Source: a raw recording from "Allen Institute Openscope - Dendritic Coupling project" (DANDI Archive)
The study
The project images distal apical dendrites and the cell bodies below them together in mouse visual cortex, to ask whether their coupling depends on how well visual input matches predictions. Mice were habituated to Gabor-patch sequences and natural movies, whose patterns were violated in later sessions.

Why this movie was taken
It is one excerpt of many recordings, not chosen for what it shows. Awake head-fixed male mouse 656228 (Cux2-CreERT2;Camk2a-tTA;Ai93, 109 days old), free to run on a wheel; lateromedial visual area. Two-photon GCaMP6f in layer 2/3 pyramidal neurons, brighter when calcium rises. Left: nominal depth 44 µm, aimed at apical dendrites (may include upper somata). Right: 144 µm, aimed at cell bodies. Bright cells can ghost between panels. Recorded at 9.5 Hz, 3 raw frames averaged per frame (about 0.3 s), 0 to 50.12 s; motion-corrected and denoised by the authors; fixed contrast set separately per panel, gamma 0.7; scale not recorded. Gabor sequences run throughout (four 0.3 s images, 0.3 s blank, every 1.5 s); pattern violations 7.8–12.0 and 34.8–40.5 s. Running (cm/s, 2.5 s means from 0 s): 1 0 0 10 8 8 6 6 5 1 4 8 0 6 15 9 1 5 4 5. Averaging blurs responses to single images.

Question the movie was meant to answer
Does calcium activity at either depth change with regular or violating sequences, or with running, and do the two planes change together?

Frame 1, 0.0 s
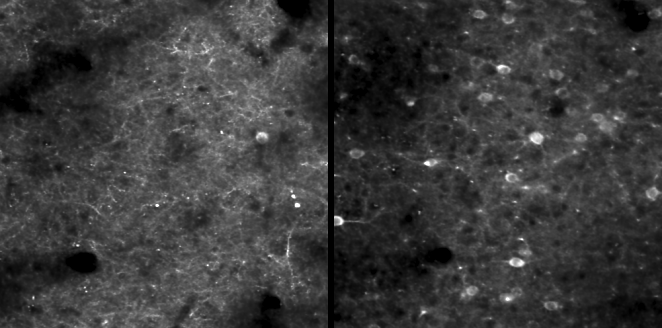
Layer 2/3 pyramidal neurons of a higher visual area are being watched at two levels: their somata, which sum input and fire, and the superficial neuropil where their apical tufts branch. In cortex generally, basal and perisomatic dendrites receive much of the feedforward visual drive, while tufts in layer 1 collect feedback and neuromodulatory input; back-propagating spikes and local dendritic spikes can link the compartments. Action potentials open voltage-gated calcium channels, and GCaMP6f reports the calcium entry, outlasting the spikes by hundreds of milliseconds. The experiment asks whether broken image sequences, or running, shift activity at either level.

Now the mouse is almost still and the sequences are regular. At the deeper plane, most somata are dim rings, because the indicator fills cytoplasm and is largely excluded from the nucleus. A few are much brighter, including a filled-looking one with proximal dendrites visible; these may be firing, or may simply express more indicator, which one frame cannot separate. The shallow plane is a felt of fine processes with a few brighter branches and one round soma, either an upper cell or a ghost. Dark gaps in both planes are probably blood vessels, with unlabelled nuclei making the smaller ones. No tuft can be assigned to a soma here.

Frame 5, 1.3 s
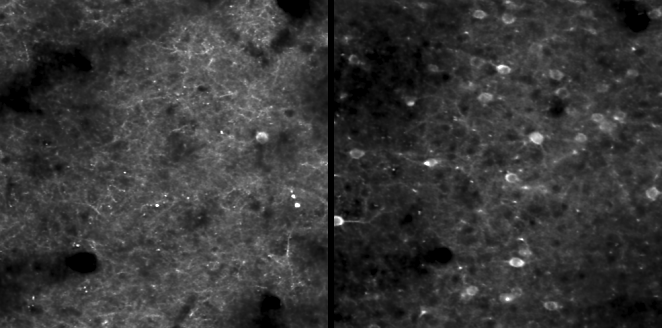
The filled-looking soma at the deeper plane was active: its GCaMP6f signal rises by 0.3 s, then falls below its starting level by 1.3 s. Expression cannot change that fast, so this is a calcium transient, probably a short burst of spikes. The decline reflects pumps and exchangers clearing calcium, together with the indicator's own slow unbinding. Its nucleus stays poorly outlined even as it dims, so this cell may also have a high baseline or indicator inside the nucleus. The other bright somata hold steady, which fits strong expression or a stable resting level better than fresh firing.

In the shallow plane, a few branches that began bright, including a cluster near the upper vessel and a long process near a lower one, fade over the same second, so they were probably caught late in their own transients. The overlap in time does not make them this soma's tuft. With the mouse nearly still and the sequences regular, activity is sparse, and one event cannot be tied to an image.

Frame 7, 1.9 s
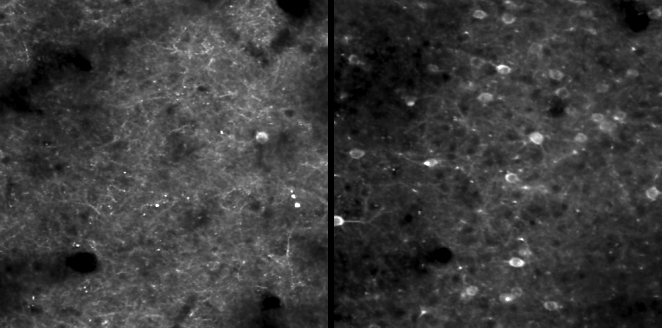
No soma or tuft branch in layer 2/3 starts a clear calcium transient of its own here, but the diffuse signal between them rises by about a tenth in both planes from 1.3 to 1.9 s. A rise spread over nearly the whole field at both depths could be pooled calcium in the neuropil, the mesh of axons and fine dendrites, although crosstalk between panels or a slight change in brightness or focus could look the same. It follows a fall of similar size over the previous second, so this is probably an ongoing fluctuation rather than one event.

The filled-looking soma does not flare again, so its earlier burst was probably brief. Several other bright somata, including one whose signal is concentrated at one pole beside a darker nucleus, have now stayed steady for about two seconds. Since GCaMP6f signals from isolated spikes usually fade within a second, this strengthens the reading that they have high expression or raised resting calcium; steady low-rate firing remains possible.

With the mouse almost still and sequences regular, individual cells give a quiet baseline, as expected from sparse firing in layer 2/3, but the shared background does not stay flat.

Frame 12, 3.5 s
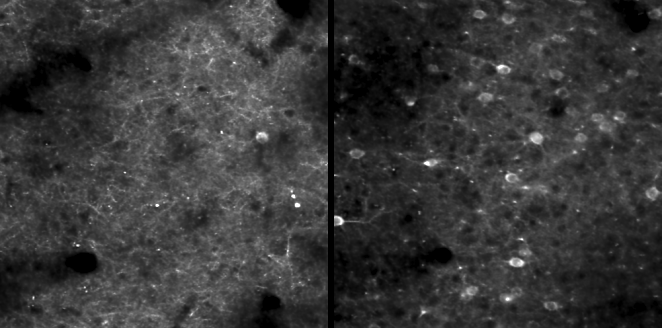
A set of widely separated dendritic branches at the shallow level fires one synchronous calcium event while the mouse is nearly still. The cluster near the upper vessel, the long process near a lower one and several shorter segments between them rise together by 2.2 s, peak at 2.5 s, drop sharply by 2.8 s and are near baseline by 3.2 s. The shallow soma holds steady, which argues against a focus shift.

The deeper plane joins in. Thin oblique processes and short segments around a small group of somata brighten on the same frames, by about a third at 2.5 s. Most lie away from the bright shallow branches, so ghosting cannot explain them all; they are probably deeper dendrites of the same neuron. The cluster and long process also faded together at the start, so this repeat suggests one tuft, invaded by a back-propagating burst or carrying a tuft-wide dendritic spike. Commonly driven separate neurons remain possible.

No sharply focused soma flares with it, so the parent may lie just above or below the plane, or outside the field. Two events cannot establish locking to the regular sequences.

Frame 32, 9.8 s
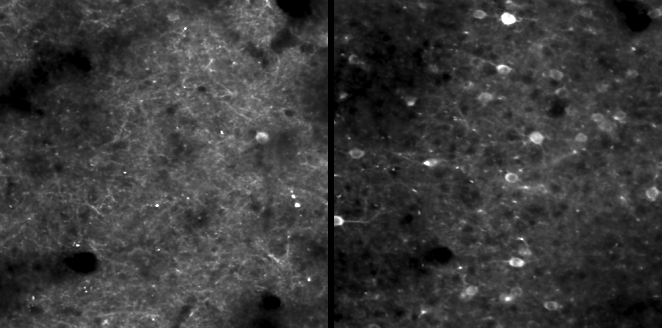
One layer 2/3 neuron at the deeper level fires strongly after running begins and the sequence violations start: its soma is a dim ring through 9.1 s and about three times brighter from 9.5 s, probably from a burst of spikes. Its neighbours mostly do not join. Because running and violations began almost together, this response cannot be assigned to either, or separated from a chance burst. The faint round shape directly above it in the shallow plane is probably its ghost.

Earlier, with the mouse still, a compact deeper structure, much smaller than a soma, fires twice, peaking at 5.0 and 6.6 s with a return to baseline between. Those peaks are about one sequence apart, each 0.2–0.3 s after a sequence starts, so it may respond to the first images. It rises weakly again at 9.5 s. An oblique shallow branch and a nearby spot beside the lower vessel brighten at 6.6 s, and the spot again at 9.8 s. As they lie at different lateral positions, ghosting is unlikely; they may be trunk and tuft of one neuron, though co-active separate cells remain possible.

A deeper soma with one bright pole and dendrites on both sides also fires briefly, at 5.7 and 7.3 s.

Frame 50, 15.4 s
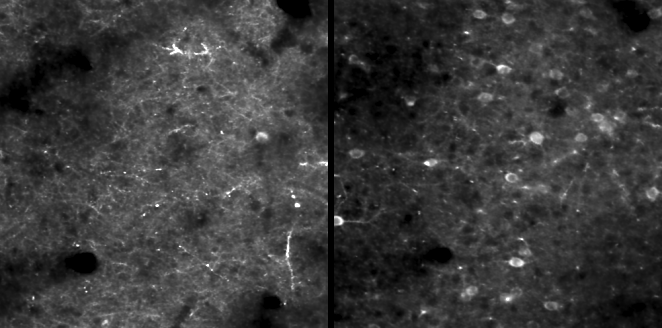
One apical dendritic tuft probably fires a strong calcium event here, its branches lighting up together from 15.1 s. They are the set that fired earlier: the cluster near the upper vessel, the long process by the lower one, and scattered segments between, with a branch at the field's edge. The same branches also rise weakly together at 11.7–12.3 s, as the last violating sequence ends. Repeats strengthen the single-tuft reading. At 15.4 s the mouse is running and sequences are regular, so an event needs neither stillness nor a violation.

At the deeper level, the thin oblique processes and short segments that rose with this tuft at 2.5 s brighten again on the same frames, by almost half at 15.4 s. They converge on a small group of somata, as dendrites would around a parent cell lying slightly out of focus there. No sharply focused soma brightens strongly yet. Most of these processes lie away from bright shallow branches, so ghosting cannot explain them.

Meanwhile the compact deeper structure fires at 12.6 s, again about 0.3 s after a sequence begins. The soma that burst at 9.5–9.8 s is recognisable as a ring again by 10.7 s, still brighter than at rest, and the shape above it fades too, supporting a ghost.

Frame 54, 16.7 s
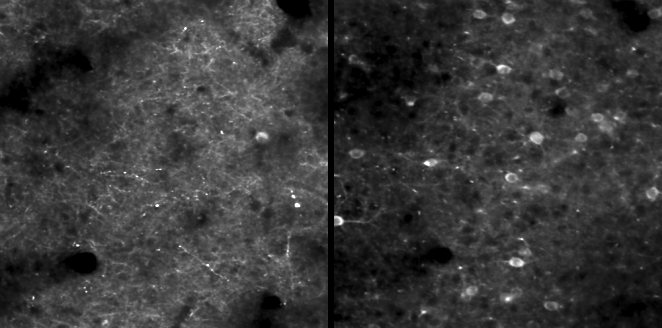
The tuft event ends over this second, as calcium is cleared and GCaMP6f unbinds: the shallow cluster, long process and scattered segments stay bright through 16.1 s, drop by 16.4 s and are near baseline by 16.7 s. The oblique processes at the deeper level fade on the same course, which strengthens the idea that they belong to the same neuron.

A deeper soma, in the small group on which those processes converge, flares at 15.8 s and is mostly back to its dim ring by 16.4 s, probably a brief burst. It brightens after the tuft and fades sooner, so it is a poor candidate for the parent; a neighbour lying slightly out of focus fits better.

Several sets of thin, beaded shallow processes rose together with the tuft at 15.1–15.4 s but now outlast it, remaining clearly bright at 16.7 s. Their slower decay suggests another source, perhaps axons or fine dendrites, driven at the same moment. All this happens during running with regular sequences, yet most neighbouring somata show no transient, so activity remains sparse.

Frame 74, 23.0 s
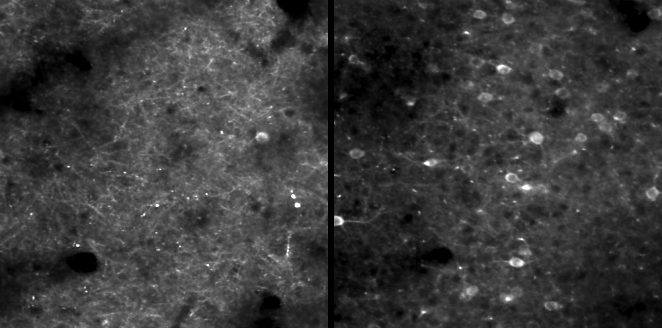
Activity in layer 2/3 passes between individual cells and processes while regular sequences continue and the running mouse slows almost to rest. The soma beside the filled-looking neuron fires a strong burst, almost three times brighter at 17.0–17.3 s and back to a dim ring by 18.9 s. A soma near the upper edge, probably the one that burst at 9.8 s, fires more weakly at 17.0, 20.2 and 21.4 s.

The compact deeper structure fires at 18.6 s and more strongly at 20.2 s, and is gone by 22.1 s. Both peaks come 0.3–0.4 s after a sequence starts, like its earlier ones, which strengthens the idea that it responds to the sequence. It lies almost beneath bright shallow spots, but their margins do not flare with it, so bleed-through is unlikely.

In the shallow plane, most beaded processes fade, but one set stays bright to 23.0 s. The tuft shows no comparable event. At 23.0 s its long process brightens modestly without the other branches, together with a deeper elongated structure beside a ring-shaped soma. Their lateral separation argues against ghosting, but one coincidence cannot establish a shared neuron or a response to slowing.

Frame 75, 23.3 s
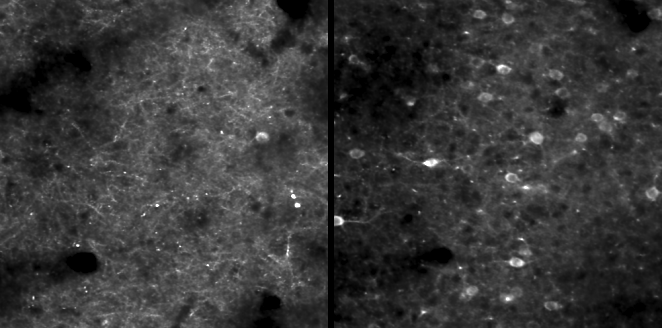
A single layer 2/3 neuron at the deeper level probably fires a burst here. At 23.0 s its GCaMP6f signal is strongest at one pole; by 23.3 s the whole soma is bright around a still darker nucleus, and its proximal dendrites stand out on both sides. Soma and dendrites brightening within one frame fits spikes opening calcium channels in the cell body and back-propagating into nearby dendrites, though dendritic input driving the cell is not excluded. Neighbouring somata hold steady, arguing against a focus shift.

No shallow branches brighten with comparable strength, so this event gives no clear sign of reaching a tuft in view; its tuft may lie elsewhere.

Meanwhile the elongated structure beside the ring-shaped soma loses much of its signal, while the shallow process near the lower vessel keeps most of its own. Their diverging decay weakens the idea of one shared neuron. With the mouse almost at rest and sequences regular, this burst requires neither running nor a violation.

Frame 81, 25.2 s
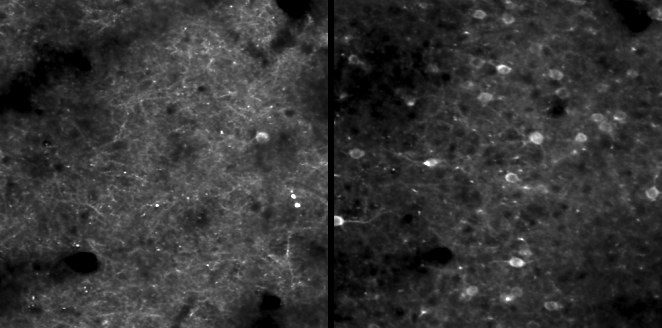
Activity passes from one layer 2/3 neuron to another at the deeper level. The cell that began bursting by 23.3 s peaks at 23.6 s, when its GCaMP6f signal fills the soma, then falls over 24.0 and 24.3 s until the darker nucleus and one bright pole show again, so the burst probably ended as calcium was cleared.

The smaller soma beside the filled-looking neuron then fires: it rises slightly at 24.3 s, flares almost threefold at 24.6 s and has lost most of that by 25.2 s. This is the cell that burst at 17.0 s during running, so it can fire in either state. A soma nearer the upper vessel nearly doubles its signal at 24.6–24.9 s; the overlap may reflect shared input or chance.

The tuft's long process brightens again at 24.3 s, and this time the edge branch and a middle segment rise slightly with it while the cluster barely changes. This may be a weak or partial tuft event, below what the indicator shows clearly in the other branches; the deeper oblique processes rise only marginally. The diffuse signal in both planes falls by about a tenth between 23 and 24 s. With sequences regular and the mouse almost still until about 25 s, none of this requires running or a violation.

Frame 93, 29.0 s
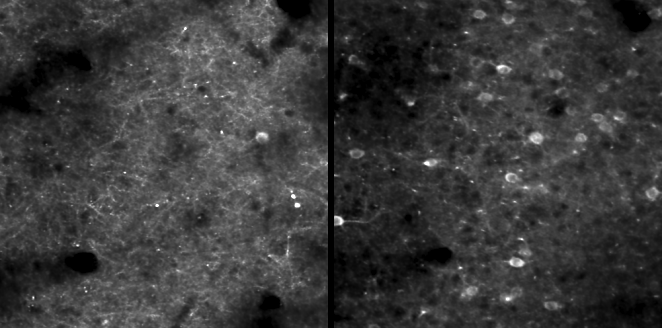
The same apical tuft probably fires again, more briefly than during its event at 15.4 s. The cluster near the upper vessel, the long process by the lower one, segments between them and a branch at the field's edge rise from 26.2 s, peak at 26.5 s and are close to baseline by 27.1 s, so the event stays above half its peak for about 0.9 s instead of 1.3 s. Less calcium probably entered, perhaps from a shorter burst or weaker dendritic spike.

The deeper oblique processes rise with it once more, faintly but well above their flicker, by about a fifth. Having now followed the tuft at 2.5, 15.4 and 26.5 s, in proportion to its strength, they are probably dendrites of the same neuron. No sharply focused soma flares, so the parent itself remains unseen. The mouse is starting to move again, but earlier events occurred in stillness and during running.

The compact deeper structure fires at 27.4 s, just after a sequence starts. Between 28.4 and 29.0 s the diffuse signal climbs by 11–13% in both planes while the mouse runs, and scattered shallow puncta brighten near the upper branches, possibly axonal boutons or spines. Other changes in the background occurred without any change in running, so this rise cannot be credited to locomotion.

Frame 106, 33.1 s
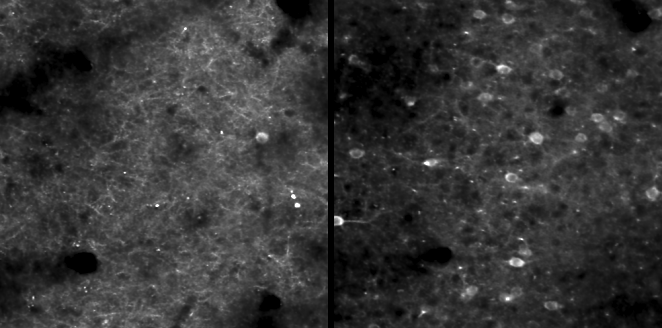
Two layer 2/3 structures at the deeper level fire nearly together while the mouse has stopped running. A soma in a small group of cells and a compact structure toward the upper edge of the field, perhaps a small or partly sectioned soma, both begin to rise at 31.5 s and are intensely bright at 31.8 s. The soma is largely back by 32.5 s, the upper structure more slowly. Such quick returns fit brief spike bursts. Most neighbours stay quiet, so this could be shared input to a few cells or chance. The grouped soma is probably the one that flared at 15.8 s during running; it now fires without the tuft, which further weakens it as the tuft's parent.

In the shallow plane, a few short processes beside the upper vessel brighten at 31.8 s. One lies directly above the upper structure and may be its ghost, but the others lie well to the side; one coincidence does not make them its dendrites. The puncta seen at 29.0 s fade, while the tuft's long process brightens slightly at 32.5 s, without the full tuft, and dims by 33.1 s.

The diffuse signal stays high in both planes during this pause and then falls together by about a tenth from 32.2 to 33.1 s, a shared fluctuation that a single pause cannot tie to stopping.

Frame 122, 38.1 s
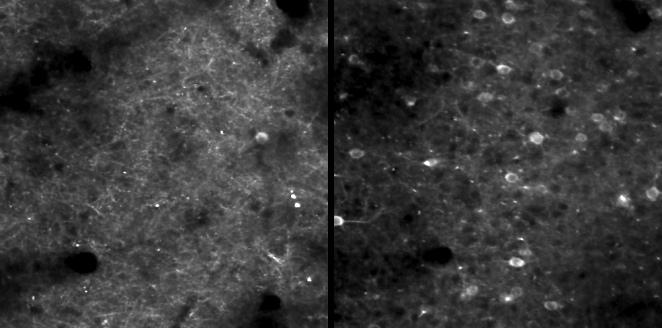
Deep and shallow processes fire together during the violations and the mouse's fastest running so far. A small deeper structure cut by the edge of the field flares almost fourfold at 36.6–37.2 s, while a curved shallow process near a lower vessel, a second beside it and a third toward the edge brighten on the same frames and fade together. They lie well away from the deeper structure, so ghosting does not explain them; they are probably parts of one neuron spanning both planes, though one event cannot prove it or say whether violation or running mattered.

The compact deeper structure now fires on successive sequences, at 33.4, 35.0, 36.6 and 38.1 s, each 0.1–0.4 s after a sequence starts. Its run begins before the violations, so it seems to follow sequence onset rather than surprise. The shallow branch near a lower vessel and the spot beside it flare at 33.7 and 38.1 s, each with one of these events, but not at 35.0 or 36.6 s. That supports a trunk-and-tuft link in which not every trunk event reaches the branch; separate cells driven by the same images remain possible.

The deeper soma that burst at 23.3 s, with one bright pole, fires again at 34.0–34.4 s. Most other somata show no transient.

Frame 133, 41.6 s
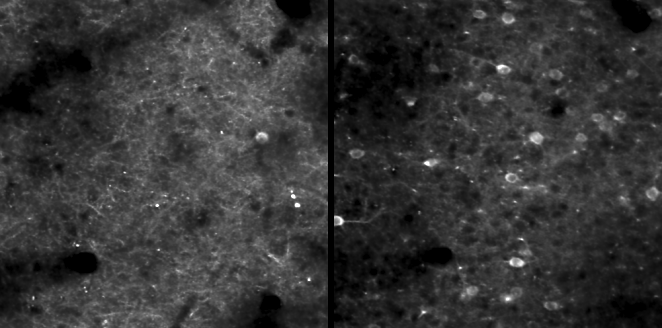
The compact deeper structure keeps firing at sequence onsets around the end of the violations: its 38.1 s flare has mostly cleared by 38.8 s, it rises weakly at 39.7 s and flares again at 41.0 s, falling by 41.6 s. The last flare comes after regular sequences resume and the mouse has nearly stopped, so neither violation nor running is required. The shallow spot and branch by the lower vessel decay more slowly after 38.1 s, do not respond at 39.7 s, and flare strongly at 41.3 s, one frame after the deeper structure. That adds support to a trunk-and-tuft link; separate cells driven by the same sequence remain possible.

A soma near the upper edge of the deeper field also flares at 41.0 s and has lost most of that by 41.6 s, probably after a brief burst; this is probably the cell that burst at 9.8 s early in running and violation, now firing without either. At 39.4–39.7 s the compact structure toward the upper edge that fired at 31.8 s and a shallow process near the upper vessel brighten and fade by 40.3 s. Their lateral offset argues against ghosting but does not prove connection.

The diffuse signal falls by 12–15% in both planes from 39.7 to 41.6 s. Falls of similar size occurred during unbroken regular sequences, so this one cannot be linked to the violations ending.

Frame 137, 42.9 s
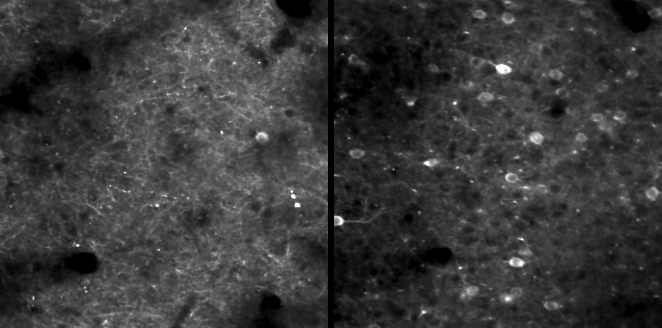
A single layer 2/3 neuron at the deeper level probably begins a spike burst at 42.9 s. Its GCaMP6f signal changes little from 41.6 to 42.6 s, with one bright pole beside a darker nucleus, then within one frame nearly doubles, fills the soma and hides the nucleus. The base of its dendrite brightens too, while the thin process running onward changes little, so this frame probably catches the start of the calcium rise. This cell lies nearer the upper vessel than the one-poled neuron that fired at 23.3 and 34.0 s, and it has been silent until now, so a steady bright resting soma does not mean a cell cannot fire. A small nearby spot rises slightly at 42.6 s and strongly at 42.9 s, perhaps a dendrite or bouton, with no clear link to the soma.

In the shallow plane, the branch by the lower vessel and its neighbouring spot have faded from their 41.3 s flare by about 42.2 s; nothing there flares with the soma. Running may be resuming and sequences are regular, but other somata show no transient, so this looks like one cell's event.

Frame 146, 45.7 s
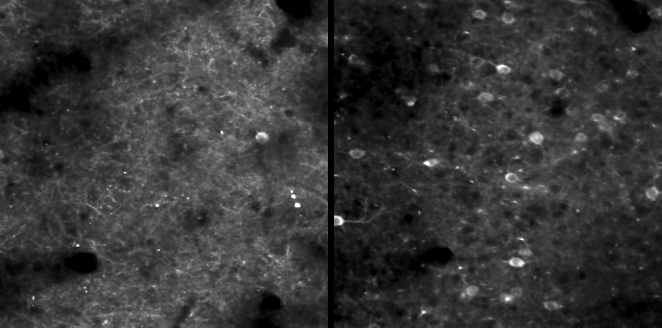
The layer 2/3 neuron that burst at 42.9 s is over its event almost as soon as it appeared: its GCaMP6f signal has dropped sharply by 43.5 s, revealing the nucleus and bright pole again, and then eases to baseline by about 44.1 s. Spiking therefore probably stopped soon after 42.9 s, and calcium was cleared. The nearby spot goes dark just as fast, but still has no visible connection to the soma.

About a second later, the elongated structure beside the ring-shaped soma flares at 44.1 s, in the part farther from that soma, and is dim again by 44.8 s. At 23.0 s it was the nearer part that flared, so these are probably two processes rather than one. The ring itself does not brighten. The soma near the upper edge that fired at 41.0 s fires again, about doubling at 44.1 s before subsiding.

In the shallow plane, part of the repeating tuft, mainly the cluster near the upper vessel, brightens briefly at 43.8 s while its long process stays flat, and a few deeper processes rise slightly. This may be a branch-limited dendritic event, although another cell's overlapping dendrite is possible. The mouse is moving slowly and sequences are regular, and activity otherwise moves cell by cell.

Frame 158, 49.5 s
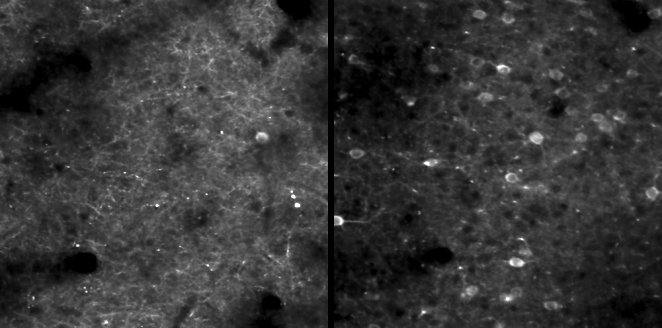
The same apical tuft probably fires once more: its long process by the lower vessel, the cluster near the upper vessel and the branch at the field's edge are at baseline through 48.2 s, bright together at 48.9–49.2 s and mostly faded by 49.5 s. This again fits a calcium event shared across one tuft, from back-propagating spikes or a dendritic spike. The event is weaker than at 15.4 s, and the deeper oblique processes barely exceed their flicker.

A deeper structure at the lower edge of the field flares on the same frames, more than doubling at 49.2 s. It stayed quiet at the earlier tuft events, so it is probably another cell firing by chance or on shared input. Beaded shallow processes between the branches brighten earlier, by 48.2 s, and remain bright as the tuft dims, so they probably belong to another source, perhaps axons.

The mouse runs slowly and sequences are regular. In layer 5 of mouse visual cortex, nearly all tuft transients also appear in proximal compartments, while weaker somatic activity can fail to reach the tuft [PMC6974354]. The tuft here, in layer 2/3, fits that pattern: its stronger events were matched by deeper processes, though no soma was traced, and many somata burst without any visible tuft event.

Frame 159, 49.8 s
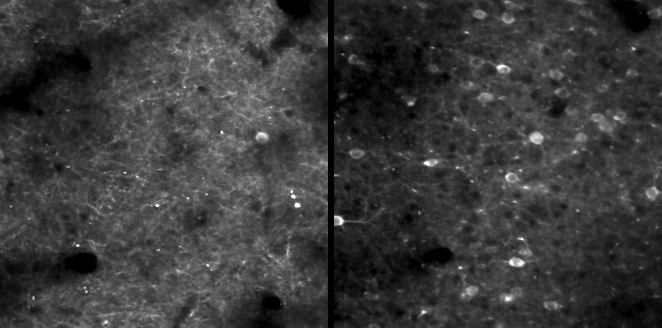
Both planes brighten together as the excerpt nears its end: the diffuse signal rises by about 9% at the shallow level and 13% at the deeper level within a third of a second. The rise covers the whole field, and the filled-looking neuron and the neighbouring rings share it rather than flaring singly. Pooled neuropil calcium could produce it, but crosstalk or a slight change in brightness or focus cannot be excluded, and swings of similar size have occurred throughout.

Against that background, the tuft that fired at 48.9 s finishes its decline, leaving only slight extra GCaMP6f signal in its long process by the lower vessel, as calcium is cleared and the indicator unbinds. The beaded processes between its branches also decline, so their activity is probably ending too.

The deeper structure at the lower edge of the field is fading from its 49.2 s flare, and no other deeper soma starts a transient. No sharply focused soma has therefore followed the tuft event within about a second, although a parent outside the field or slightly off the plane would be missed. Slow running and regular sequences continue.

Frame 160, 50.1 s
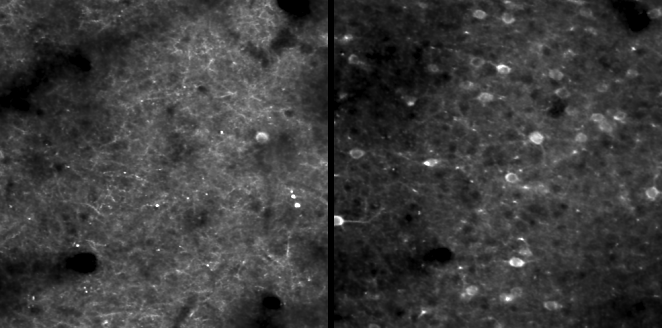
The shared brightening continues in this last third of a second, by about 4% more in both planes, while no soma at the deeper level starts a clear calcium transient. The ring-shaped cells, the neurons that burst earlier and the filled-looking neuron keep their GCaMP6f signal, as does the shallow soma. Relative to the rising background, the beaded processes and the tuft's long process lose a little more, which fits leftover calcium being cleared. A few deeper puncta and short process segments vary slightly.

The steadiness of these bright cells when nothing is firing supports strong expression or raised resting calcium as the reason they stand out, although steady low-rate firing remains possible. The mouse is still running slowly and sequences are regular, so single-cell activity ends as sparse as it began. A link between the planes is suggested by the deeper processes that rose with the stronger tuft events, but it cannot be settled here, because no tuft was traced to its own soma.

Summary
Layer 2/3 pyramidal neurons combine input on dendrites and somata. Spikes and dendritic events admit calcium, which GCaMP6f reports. Throughout the movie, single-cell activity was sparse and moved from cell to cell. Deeper somata flared and usually recovered within about a second, as at 9.5–9.8, 17.0, 23.3–23.6, 24.6 and 42.9 s, which fits short spike bursts followed by calcium clearance. In the shallow plane, scattered branches, probably one neuron's apical tuft, lit up together at 2.2–2.5, 15.1–16.1, 26.2–26.8 and 48.9–49.2 s, weakly at 12.0 and perhaps 24.3 s, and were fading at the start. Thin deeper processes converging on a small group of somata rose with the stronger events. No sharply focused soma flared repeatedly with the tuft. A compact deeper structure fired 13 times, always within about 0.4 s of a sequence starting. Most bright somata stayed steady, probably because of strong expression or raised resting calcium. The diffuse background of both planes fluctuated together by up to about a tenth and was rising at the end.

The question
Partly. Regular sequences: the compact structure was locked to sequence onset, in both regular and violating sequences, but skipped many. The deeper field also varied by 1–2% at the sequence rate, which is too weak to trust from one excerpt. Violations and running: field brightness showed no consistent change with violations (7.8–12.0, 34.8–40.5 s) and did not follow running speed. One soma fired at 9.5–9.8 s, but running and violation began almost together, and the same cell fired again with neither at 41.0 s. The tuft fired strongly in stillness (2.5 s) and running (15.4 s) with regular sequences, and weakly as the first violation ended. Another set of shallow processes, with a deeper structure at the field's edge, fired once at 36.6–37.2 s, during violation and the fastest running. The planes do change together in places: the tuft with its deeper processes, that 36.9 s set, and the compact structure with a shallow branch and spot at several of its events. No tuft was traced to its soma. The shared background cannot be read as neural coupling, because crosstalk, brightness or focus could produce it. Two violation periods are few, and averaging hides responses to single images.

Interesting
The putative tuft and the deeper processes rose on the same frames, roughly in proportion: about a third to a half for the stronger events, a fifth at 26.5 s, barely at 48.9 s. They are probably one neuron whose soma lies slightly off the plane. In layer 5 of mouse visual cortex, tuft transients are almost always shared with proximal compartments [PMC6974354]. Confidence is fairly high for a shared source, low for the direction of spread. Volume imaging with sparse labelling would test it.

The compact structure fired near the start of 13 of 34 sequences, in runs such as every one from 33.4 to 41.0 s, then stopped. It may be a dendrite or small cell driven by the first images, with changing excitability. Confidence is high for the locking, low for its identity. Comparing image positions over the full session would test the preference.

Beaded shallow processes rose with the tuft at 15.1 s but outlasted it, and led it at 48.2 s. They could be axons or fine dendrites that share its input. Confidence is low. Cross-correlation over the full session, then axon-targeted GCaMP, would test it.

